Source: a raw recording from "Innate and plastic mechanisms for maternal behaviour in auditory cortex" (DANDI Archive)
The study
Virgin female mice can learn to retrieve isolated pups while co-housed with a mother and litter. The authors image calcium in excitatory or inhibitory neurons of auditory cortex while playing tones, pup distress calls, or calls morphed in tempo, to ask how much of the sensitivity to calls is innate and how much depends on experience.

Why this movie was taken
NV37 (C57BL/6) was imaged at baseline, at first retrieval and 24 h later, with retrieval tested every 12 h; this is the first-retrieval stage. In vivo two-photon imaging of excitatory neurons, one grey panel; a cell brightens as calcium rises with firing. The indicator is not named. Calls with changed intervals between syllables were played (61f is listed as a prototype call; the other numbers in the session name are unexplained). Sound times are not stored, so no change can be tied to a call. About 3.9 frames per s, 59 s, taken from raw frames 31-264 of 2020. Running mean of 3 frames (0.8 s), light smoothing, fixed contrast, no motion or bleaching correction. Scale not recorded; orientation may be rotated or mirrored.

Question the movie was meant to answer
Which excitatory neurons, if any, change in calcium while calls of different tempo are played, and when?

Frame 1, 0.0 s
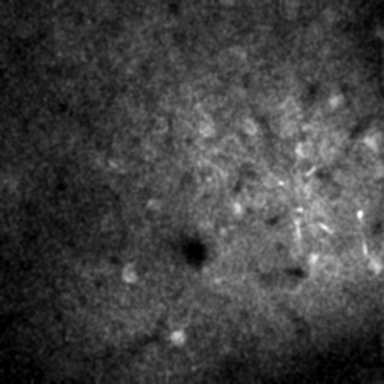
Excitatory neurons of a virgin female's auditory cortex are being watched for calcium entry as she hears pup calls with altered intervals between syllables. When such a neuron fires, voltage-gated channels admit calcium, which the indicator reports as a brightening that usually outlasts the spikes by a second or so. Single syllables may therefore merge, and this movie's sampling and averaging blur them further. Inhibitory neurons, not reported here, help shape how excitatory cells follow a rhythm. In other work, cortical excitatory cells fire sparsely, and auditory cortex responses to pup calls grew in co-housed virgins up to the onset of retrieval (PMC8387235). This session catches the circuit at first retrieval.

At this moment a scattered minority of cell bodies stands out from a diffuse haze of neuropil, the mesh of dendrites and axons around them. Several look like rings with dimmer centres, as expected if the indicator is kept out of the nucleus. The short bright strands and spots are probably dendrites or axons crossing the plane, and the round black gap is probably a blood vessel, which holds no indicator. One frame cannot separate firing from strong indicator expression or high resting calcium, so the brighter cells give a starting level, not evidence of a response.

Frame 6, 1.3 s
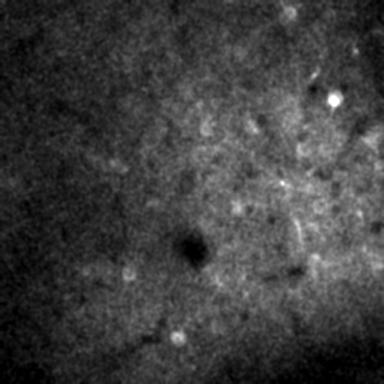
One excitatory neuron has probably just fired a burst: its cell body, only modestly bright at the start, rises steeply from about 0.8 s and is brilliant by 1.0-1.3 s, with a short process lit beneath it. Spikes opening voltage-gated calcium channels would load the cell this fast. A second neuron, at the tissue's upper margin, is almost invisible at 0.5 s and clearly bright by 1.3 s, so it has probably begun firing a fraction of a second later. Most other cell bodies show no comparable rise, including the bright cell far below them, so a general brightness change cannot explain this, and the response looks sparse.

A cell body at the tissue's edge does the opposite. It and a thin process running from it to a bright spot are lit as the recording opens and fade together over about a second, as if this neuron fired just before the start and is now clearing calcium from soma and dendrite.

Other thin processes peak around 0.3-0.8 s and then fade, so their initial brightness was partly transient. They may be dendrites carrying back-propagating spikes or local dendritic calcium signals, or active axons. Their roughly radial layout hints at one parent neuron out of plane, but this is a guess.

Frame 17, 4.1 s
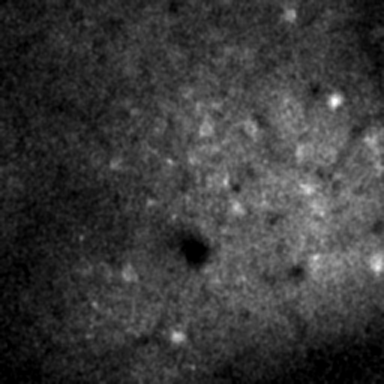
The neuron at the tissue's edge, below the first cell, has probably fired again while the first recovers. Its body is faint at 2.3 s after the fading seen at the start, more than doubles by 3.1 s and stays bright to 4.1 s. Its rise comes nearly two seconds after the first cell's, so the two did not fire as one synchronous volley. Different inputs or tempo preferences could separate them, but so could spontaneous firing. Its thin process does not light again, so this event may have invaded the branch less than the earlier one.

The upper-margin neuron keeps gaining calcium until about 2.6 s and then loses about a third of its signal by 4.1 s, one rise and fall consistent with a short burst.

The first neuron's calcium falls slowly: its body is still brilliant at 2.6-3.1 s and only clearly dimmer and smaller by 4.1 s. Pumps and exchangers are probably clearing calcium as the indicator unbinds, though a few later spikes could prolong the signal. The thin processes lost their signal by about 2.3 s, as expected of small compartments that clear calcium quickly.

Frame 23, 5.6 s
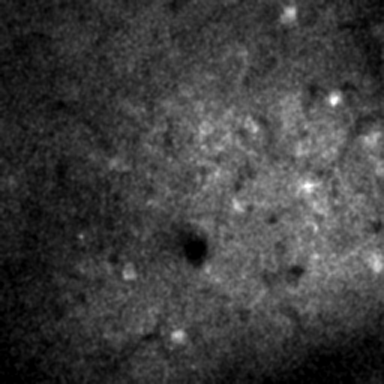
An excitatory neuron lying among the central cells may have fired. Its body and the short branches leaving it brighten between 4.1 and 4.6 s, dip by about 5.1 s and recover by 5.6 s. Spikes that back-propagate into proximal dendrites would load body and branches together, and a second burst could explain the recovery. But the branches also change shape, from a V to a slanted streak to a compact body, while dark vessel-like gaps widen nearby, so some of the rise and dip may be different parts of the cell entering focus.

The neuron near the tissue's upper margin has probably fired a second time. After falling through 4.1 s it regains its earlier peak by about 5.4 s, a rise of more than half. Its timing roughly matches the central cell's, so shared input is possible, but two cells are too few to show it.

The edge neuron that rose earlier stays bright, perhaps slightly weaker, which fits slow calcium clearance. Most other cell bodies show no clear transient, so activity still looks sparse.

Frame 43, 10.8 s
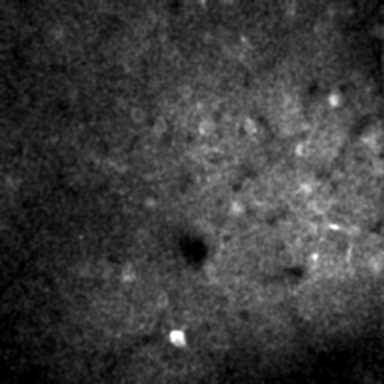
The neuron among the central cells has now almost certainly fired. Its body and a tapering extension, probably a proximal dendrite, become brilliant between 6.4 and 7.4 s, stay so at 8.2 s, then fade to near baseline by 10.8 s. This fast rise and slow fall, while nearby cells and vessel-like gaps change little, favours calcium entry and clearance over a focus shift.

The upper neuron that burst near 1 s fires with it: still recovering, it jumps by nearly half between 6.4 and 7.2 s, and again more weakly by 9.7 s. Fine processes and spots beyond the large vessel-like gap also light around 6.9-7.4 s and mostly fade by 8.2 s, so several structures may share an input, though spontaneous overlap is possible.

The lowest bright soma, beyond the gap, was steady from the start until 10.0 s and about doubles its signal by 10.8 s, so it too has probably burst. The spots near it had lit about three seconds earlier, too early to be this burst spreading outward; they may be another neuron's axons or dendrites. A different branched process is lit at 10.8 s.

The upper-margin cell fades smoothly from view, as calcium clearance would predict, and the edge neuron slowly dims.

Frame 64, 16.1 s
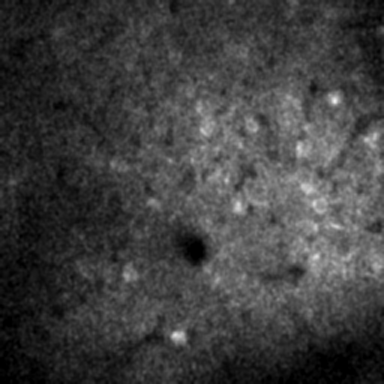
The excitatory neurons have entered a quieter spell, in which clearing calcium outweighs new firing. The neuron beyond the large vessel-like gap, brilliant at 10.8 s, dims steadily through 13.3 s and more slowly after that, but its body remains visible. One burst followed by pumping, exchange and indicator unbinding would explain this decay. No other cell body shows a comparable steep rise, so whatever sounds were played, they did not drive a strong volley in the neurons in view.

The branched process loses most of its signal by 11.8 s and is invisible by 12.5 s, much faster than the cell body. A short segment returns faintly at 15.4-16.1 s, perhaps with renewed activity in the same dendrite or axon. Other thin processes, near the upper bright neuron and toward the tissue's lower edge, appear only around 14.3 s, suggesting brief calcium signals in fibres whose parent cells are unknown.

A ring-shaped cell becomes distinct at 16.1 s, but with little gain in brightness; a slight focus change could explain it.

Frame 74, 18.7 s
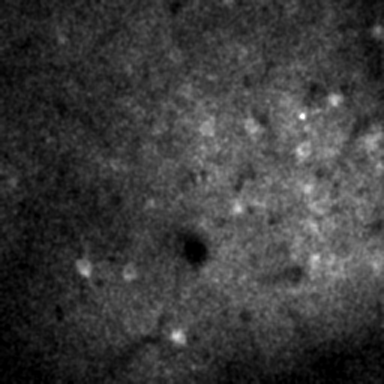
The quiet spell ends with a probable burst in another excitatory neuron, beyond the large vessel-like gap and next to a ring-shaped cell body. Barely detectable until 16.9 s, it shows a lit rim by 17.4 s, peaks around 17.9-18.2 s and is already fading at 18.7 s. A faint process above it lights too, probably a proximal dendrite loaded by back-propagating spikes. Its ring-shaped neighbour shows no matching rise, so adjacent cells are not simply firing together; they may receive different inputs, or this burst may be spontaneous.

Far from it, near the upper bright neuron, a tiny spot becomes intense by 17.9 s and stays so at 18.7 s, with a fainter thread alongside. It is much too small for a cell body, so it is probably a dendrite crossing the plane or an axonal swelling, active or newly in focus; its parent is unknown.

The ring-shaped cell that emerged at 16.1 s loses its sharp outline by 16.6 s, consistent with the slight focus change suspected earlier.

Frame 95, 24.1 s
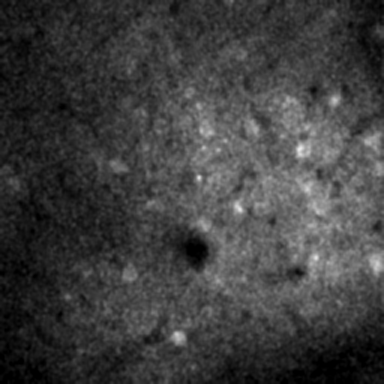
The excitatory neurons are again mostly clearing calcium, with only modest new gains. The neuron beyond the large vessel-like gap that burst near 18 s loses most of its signal by 20.5-21.5 s and is lost in the neuropil by 24.1 s. That steady fall, while its ring-shaped neighbour stays visible, supports a single burst followed by extrusion and indicator unbinding rather than a loss of focus.

The intense spot near the upper bright neuron holds until 19.5 s, shrinks by 20.5 s and is almost gone by 22.3 s. A small dendritic or axonal compartment clearing calcium would do this, though slipping out of focus could too.

A ring-shaped neuron below that spot brightens moderately by 20.5-22.3 s and stays up, as does a cell body at the tissue's edge from about 21.5 s. Both may be firing at low rates, but the gains are small and slow, so a slight depth change remains possible. Nothing suggests a shared volley.

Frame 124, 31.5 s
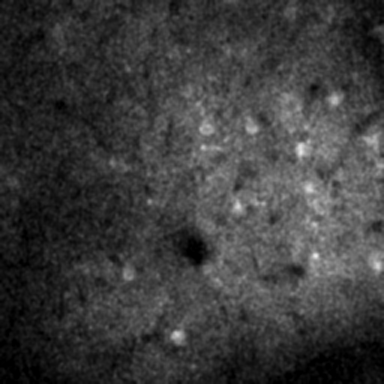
A cell body and several small compartments load with calcium almost together. In the dimmer tissue, a modest cell body rises steeply from about 24.1 s, reaches roughly three times its level by 25.3-26.1 s and falls by half by 27.4 s, as expected of a burst. A compact spot between the large vessel-like gap and the ring-shaped neurons rises over the same half second, holds to 26.9 s and is nearly gone by 28.9 s. It is much smaller than a soma, so it is probably a dendrite in cross-section or an axonal swelling. Three other specks, one beside the gap and two beyond it, light around 24.3-24.8 s and fade within about a second. Shared input could recruit these scattered structures, or some could be parts of one active axon; chance overlap is not excluded. Neighbouring somata and the gap stay steady, which argues against a focus change.

Activity then moves elsewhere. A faint cell in the far dimmer tissue gains modestly by 27.1 s, and the upper-margin neuron rises from almost nothing at 28.7 s to a clear peak at 29.7 s, then decays slowly. Other tiny spots flash at 26.6 and 30.2 s, and a thin thread appears beneath a ring-shaped neuron at 31.5 s. The brightest somata hold roughly steady, consistent with high resting calcium, strong expression or low-rate firing.

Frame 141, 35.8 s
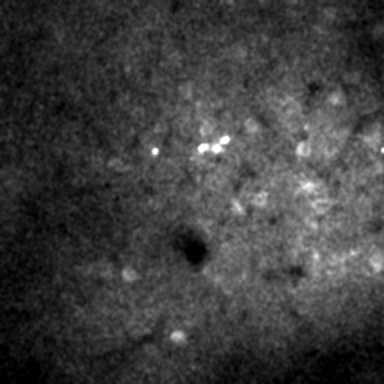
Calcium is building up in a beaded process below a ring-shaped neuron. A faint thread at 31.5 s resolves into two beads by 32.3-33.0 s and three by 33.8 s, all brilliant by 35.1 s and still so at 35.8 s. This gradual, shared rise suggests repeated spikes loading one axon's swellings, or a dendrite weaving through the plane, faster than calcium is cleared. The thread at 31.5 s was therefore probably the start of this activity. The ring-shaped neuron above does not brighten with it, so the parent cell is unknown. A separate spot toward the dimmer tissue follows by 34.3 s, perhaps on the same fibre, and a small spot at the tissue's edge lights from 34.6 s.

A central neuron beside a steady cell body flares from 34.3 s to a peak at 35.1 s, then loses about half its signal and becomes a dim ring by 35.8 s. A few spikes would explain this rise and fall, and the ring fits an indicator kept out of the nucleus. The central neuron that fired near 7 s begins to brighten again as this one fades. Another bright cell turns ring-like, so a slight depth shift may add to these changes, but tissue without transients looks the same throughout.

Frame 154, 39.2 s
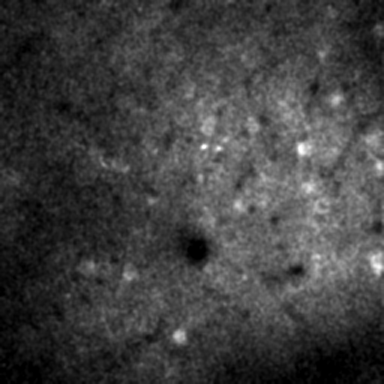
The beaded process is now clearing calcium, while neurons elsewhere have probably fired. The three beads shrink together from about 36.4 s; one is nearly gone by 38.1 s and two small points remain at 39.2 s. The separate spot toward the dimmer tissue fades over the same period and is lost by about 38.1 s. This shared rise and fall strengthens the idea of one fibre, though shared input to separate fibres could do the same.

The central neuron that fired near 7 s reaches a brief peak at 36.1 s and is back near its starting level by 37.1 s, so a few spikes are likely. Small spots scattered below the beads light at 36.1-36.4 s too.

At the edge, a body with a tapering process lights by 36.4 s and peaks at 36.9-37.4 s. By 38.1 s the process is almost dark while the body stays bright, dimming further by 39.2 s. Spikes loading a soma and its proximal dendrite would fit, because the thinner compartment clears calcium faster, but the field cuts the structure off and it could be a dendritic branch.

A second edge neuron, the one that fired in the first seconds, gains signal by 38.7-39.2 s, perhaps with modest firing. The ring-shaped cell nearer the centre becomes more compact and brighter, which slight refocusing could also explain.

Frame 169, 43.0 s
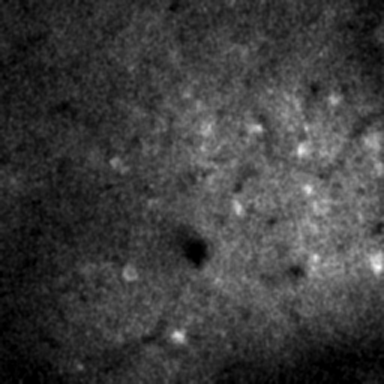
A neuron at the tissue's edge, already bright at 39.2 s, has probably fired again. By 40.5 s a thin process running from its body lights along its length and ends in an intense spot. Both are still brilliant at 41.0 s, when the body is also brighter. By 41.7 s only the spot remains clear, and by 42.5 s it is almost gone, while the body stays bright to 43.0 s. The same process and spot were lit on this cell as the recording opened, so they are probably a fixed proximal dendrite that spikes invade on some occasions; the thin branch clears calcium sooner than the soma. The spot may be where the dendrite turns through the plane.

The central cell bodies add little. The one that peaked near 36 s stays moderately bright, and its small gain around 39.9 s comes while the tissue slides slightly sideways, so it is weak evidence of firing. The two remaining beads weaken slowly and are lost by 43.0 s, completing that fibre's recovery.

In the dimmer tissue, a streak lit at 39.9 s fades and a faint ring-shaped body appears beside it by 42.5 s. Another ring-shaped cell loses its outline, so a small depth shift may contribute there. Firing remains sparse and staggered.

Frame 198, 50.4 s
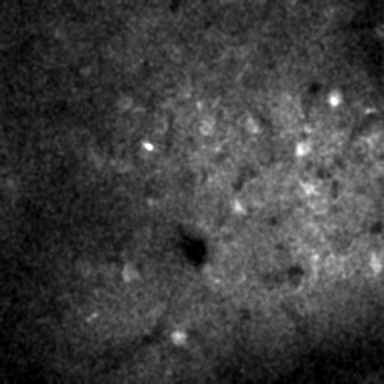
The upper neuron that burst near 1 and 7 s has probably fired another strong burst. Its body is only modestly bright through 46.6 s, becomes brilliant by 47.6-47.9 s, stays so at 49.2 s and is smaller and dimmer by 50.4 s. Neighbouring somata show no matching jump, which favours spike-driven calcium entry, then slow clearance, over refocusing.

In the dimmer tissue across from it, a compact spot is faint at 47.9 s and brilliant by 48.4-48.9 s, falls to about half by 49.7 s and brightens again by 50.4 s. It is probably a dendrite or axonal swelling loaded twice. Its first rise follows the neuron's by roughly half a second, but its second has no counterpart there, so a direct link is not supported.

The edge neuron whose dendrite lit near 41 s gains calcium again at 43.3-43.8 s and then declines, with some fluctuation, to 50.4 s. Just after that rise, several small spots around the lowest bright neuron light together at 44.0-44.3 s and are nearly gone by 45.6 s, while that soma stays steady. Active swellings on one or more passing axons, or brief dendritic signals, would fit.

The central neuron begins to brighten at 50.4 s with a star-shaped outline, probably short dendrites; nearby dark gaps sharpen too, so a slight depth shift may contribute.

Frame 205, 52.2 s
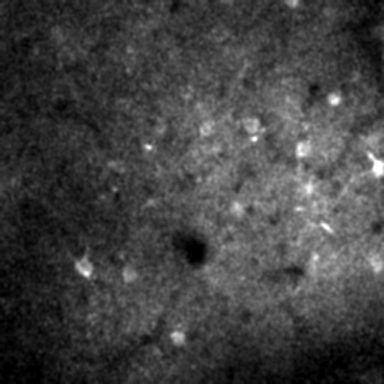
Several excitatory neurons have probably begun firing within about half a second of each other, a strong candidate for a shared volley. At the tissue's edge, the neuron that lit near 37 s starts to rise by 51.5 s and is brilliant, with the same short process, by 52.2 s. Beyond the large vessel-like gap, the neuron that burst near 18 s rises over the same period with two fine branches, probably dendrites. By 52.0-52.2 s a cell at the upper margin, a spot beneath a ring-shaped neuron and a short streak near the central cells also light. Shared input, perhaps sound-driven, could recruit them together, but so could spontaneous activity. Most other somata stay steady, and tissue without transients keeps its pattern, so a depth shift is unlikely to explain the cluster, though dark gaps change shape slightly around 51.2-51.7 s.

Just before this, the star-shaped central neuron peaks at 50.9 s and fades by 51.7 s, probably after a short burst. A thin process peaks at 50.9-51.2 s and fades. The compact spot in the dimmer tissue reaches its second peak over the same time and has lost most of its signal by 52.2 s.

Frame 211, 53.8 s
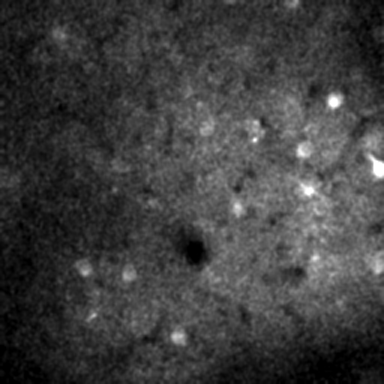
The cluster of activity now spreads to more excitatory neurons while the earlier ones begin clearing calcium. The central neuron, the star-shaped cell that also fired near 7 s, is modest at 52.2 s but brilliant by 52.7-53.0 s, with thin processes lit on opposite sides. By 53.8 s those processes have nearly gone while the body stays bright, as expected if back-propagating spikes loaded thin dendrites that clear calcium first. A faint cell with a process in the far dimmer tissue also emerges by 52.5-53.0 s. The upper neuron joins last: still falling at 53.3 s, it rises by nearly half by 53.8 s, a jump as steep as its earlier bursts. Recruitment is thus staggered over one to two seconds rather than strictly synchronous. Shared input or a spreading network event remains possible but unproven.

The neuron beyond the large vessel-like gap loses its branches by about 53.0 s and then dims, whereas the edge neuron stays brilliant, perhaps through a larger burst or continued spiking.

Three spots around a ring-shaped neuron peak together near 52.7-53.0 s and fade, without its soma flaring; they may be swellings of a passing axon or bits of dendrite. The short streak also fades.

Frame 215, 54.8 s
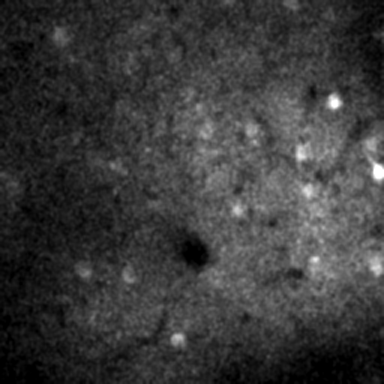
The excitatory neurons are now mainly clearing calcium after the cluster of firing, though two still hold a large load. The central neuron that peaked near 53 s dims steadily through 54.0-54.5 s and is only modestly bright by 54.8 s. A single short burst followed by extrusion and indicator unbinding would explain this. The neuron beyond the large vessel-like gap also keeps fading.

The edge neuron has barely begun to recover: its body remains brilliant, its signal creeping up until about 54.5 s, and its short process, probably a proximal dendrite, thins but stays visible. Continued spikes could sustain it, though its saturated body hides the true time course. The upper neuron, the last to join, peaks at 54.0-54.5 s and dips slightly by 54.8 s.

The spot beneath a ring-shaped neuron and a short streak beyond the gap both lose most of their signal by about 54.3-54.5 s, as expected of thin compartments. A second edge neuron gains modestly by 54.3 s, perhaps with a few spikes. The tissue slides slightly sideways over the same second and dark gaps near the central cell change shape, so weak changes here are uncertain.

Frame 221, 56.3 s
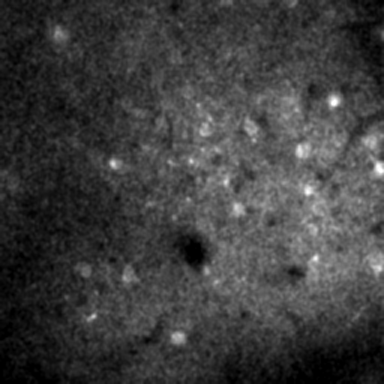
Brief calcium signals in fine processes now dominate, while the neurons that fired earlier keep recovering. A thin process among the central somata lights along its length by 55.3 s, is strongest at 55.6-55.8 s and is gone by 56.3 s. That rapid rise and fall fits a dendrite or axon that loads with a few spikes and clears quickly; no nearby soma flares with it, so its parent is unknown.

As it fades, a short streak below the ring-shaped neurons beyond the large vessel-like gap lights by 55.8 s and stays bright. A compact body in the dimmer tissue rises from 56.1 s, and several small spots between it and the central cells appear by 56.3 s. Shared input could activate these together, but two central cell bodies sharpen into rings and dark gaps widen, so a slight depth shift may have exposed some of them.

The edge neuron's body finally shrinks and its process fades, consistent with slow clearance of a large calcium load.

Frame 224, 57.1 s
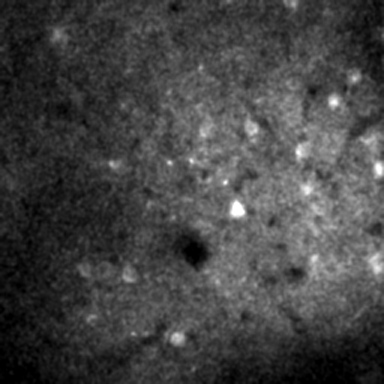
A neuron among the central cells, close to the large vessel-like gap, has probably just fired a strong burst. Its body is modest through 56.6 s, clearly brighter by 56.8 s and brilliant by 57.1 s, with a triangular outline that suggests a pyramidal cell. Neighbouring somata and vessel-like gaps change little, so spikes admitting calcium explain this better than refocusing. The cell was visible but steady throughout the preceding 56 s, so a resting glow did not mean it was unable to respond, and this is its first clear burst of the recording.

Three small spots between this neuron and the dimmer tissue sharpen together by 56.6 s, before its rise, and weaken only slightly by 57.1 s. They are probably axonal swellings or dendrites, perhaps sharing input with it; the order alone shows no link.

The compact body in the dimmer tissue and the short streak beyond the gap lose signal, so both were brief events. A cell near the upper bright neuron and a faint ring between two ring-shaped cells appear by 57.1 s, through modest firing or a slight depth shift.

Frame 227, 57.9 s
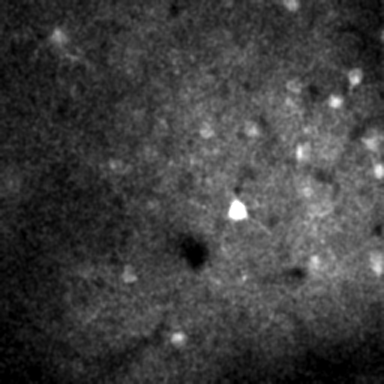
The pyramidal-like neuron near the large vessel-like gap is still loading or holding calcium, and the signal now reaches its dendrites. A thin straight process leaves one corner of the body, just detectable at 57.3 s and clear at 57.6-57.9 s, while a short stub shows at the opposite apex. Back-propagating spikes opening calcium channels along proximal dendrites would explain this, and the sustained branch signal suggests continued firing. The body looks larger because its signal is saturated, not because it swells, so its true peak is hidden.

The three small spots fade by 57.3 s and are lost by 57.6 s as this neuron strengthens, which gives no support for a shared sustained drive.

The cell near the upper bright neuron brightens by 57.3 s with a short process, then becomes ring-like by 57.9 s. A faint cell in the far dimmer tissue gains branches by 57.6-57.9 s. Both may have fired modestly, but other somata also sharpen or vanish, so a slight depth shift probably contributes.

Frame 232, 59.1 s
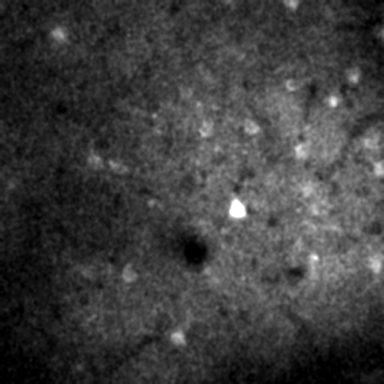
The pyramidal-like neuron has probably stopped its burst and begun clearing calcium. Its thin dendrite weakens by 58.1 s and is lost by 58.4 s, while the body stays saturated and shrinks only slightly by 59.1 s. The larger soma should clear more slowly, and this quick branch loss weakens my suggestion of sustained firing. The faint cell in the far dimmer tissue likewise loses its branches by about 58.4 s but keeps a bright body.

Between them, two small neighbouring structures brighten gradually from 58.4 s to 59.1 s, perhaps from modest firing, and a tiny spot nearby peaks at 58.6-58.9 s. Vessel-like gaps among the upper bright cells change over the same period and several somata there dim or become ring-like, so a slight depth shift probably contributes.

The recording closes with firing still sparse and mostly staggered; without sound times, tempo sensitivity cannot be separated from spontaneous activity.

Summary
Auditory cortex excitatory neurons admit calcium when they spike, and pumps and exchangers then clear it. Here, individual cell bodies brightened over about half a second to a second and recovered over one to many seconds, while thin processes lit with them often faded sooner, as expected of small compartments. A small set of neurons fired, several of them repeatedly: an upper neuron near 1, 7, 9.7, 47.6 and 53.8 s; an upper-margin neuron near 1.3, 5 and 29.5 s; an edge neuron near 3, 40-41 and 43.5 s; a central neuron at 6.4-8.2 s and again, more briefly, near 36, 50.9 and 53 s; the lowest bright soma near 10.8 s; its neighbour beyond the large vessel-like gap near 18 and 52 s; a second edge neuron near 37 and 52 s; and a cell body in the dimmer tissue near 25 and 56.5 s. A pyramidal-like neuron burst for the first time near 57 s. A beaded fibre loaded over 31.5-35.8 s and recovered by 43 s. Many other somata showed no clear transient. Tissue without transients kept the same pattern throughout, so no large depth change occurred, though small brief shifts may explain some weaker changes.

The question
Partly. The movie shows that a minority of excitatory neurons change in calcium, and roughly when. The strongest cases are the upper neuron (1.0-1.3, 47.6-50.4 and 53.5-54.5 s), the central neuron (6.4-8.2 s), the two neurons beyond the vessel-like gap (10.8 s; 17.4-18.7 and 51.5-53 s), the cell body in the dimmer tissue (24.1-27.4 s), the second edge neuron (36.4-38 and from 51.5 s) and the pyramidal-like neuron (56.8-59.1 s), because nearby somata or gaps changed little or their rise and fall was clear. Averaging blurs onsets by up to about 0.8 s. The movie does not show whether any cell responded to calls or preferred a tempo: sound times are missing, so spontaneous firing remains possible.

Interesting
1. Firing sometimes clustered. A cell body, a spot and three specks rose within about half a second near 24.5 s, and several neurons rose around 51.5-53.8 s, the upper neuron last. They may share input or have joined a spontaneous network event. I am fairly sure of the firing, but not of its cause or whether the overlap exceeds chance. Motion-corrected traces from all 2020 frames, compared with time-shuffled traces and sound times, would test this.

2. Beads below a ring-shaped neuron rose and fell together (31.5-43 s) without that soma brightening. They may be swellings of one active axon from elsewhere, or a dendrite weaving through the plane. One fibre seems likely, but its type is uncertain. Fast volume imaging and tracing would decide.

3. Visible resting somata were not all silent or tonically active. The lowest bright soma was steady for 10 s, about doubled near 10.8 s, and had returned to its old level by about 22 s, where it stayed; the pyramidal-like neuron was steady for 56 s before its burst. Strong expression or high resting calcium could set their baseline, and I cannot choose between them. Cell-attached recording, or a calcium-independent reference fluorophore, would help separate them.

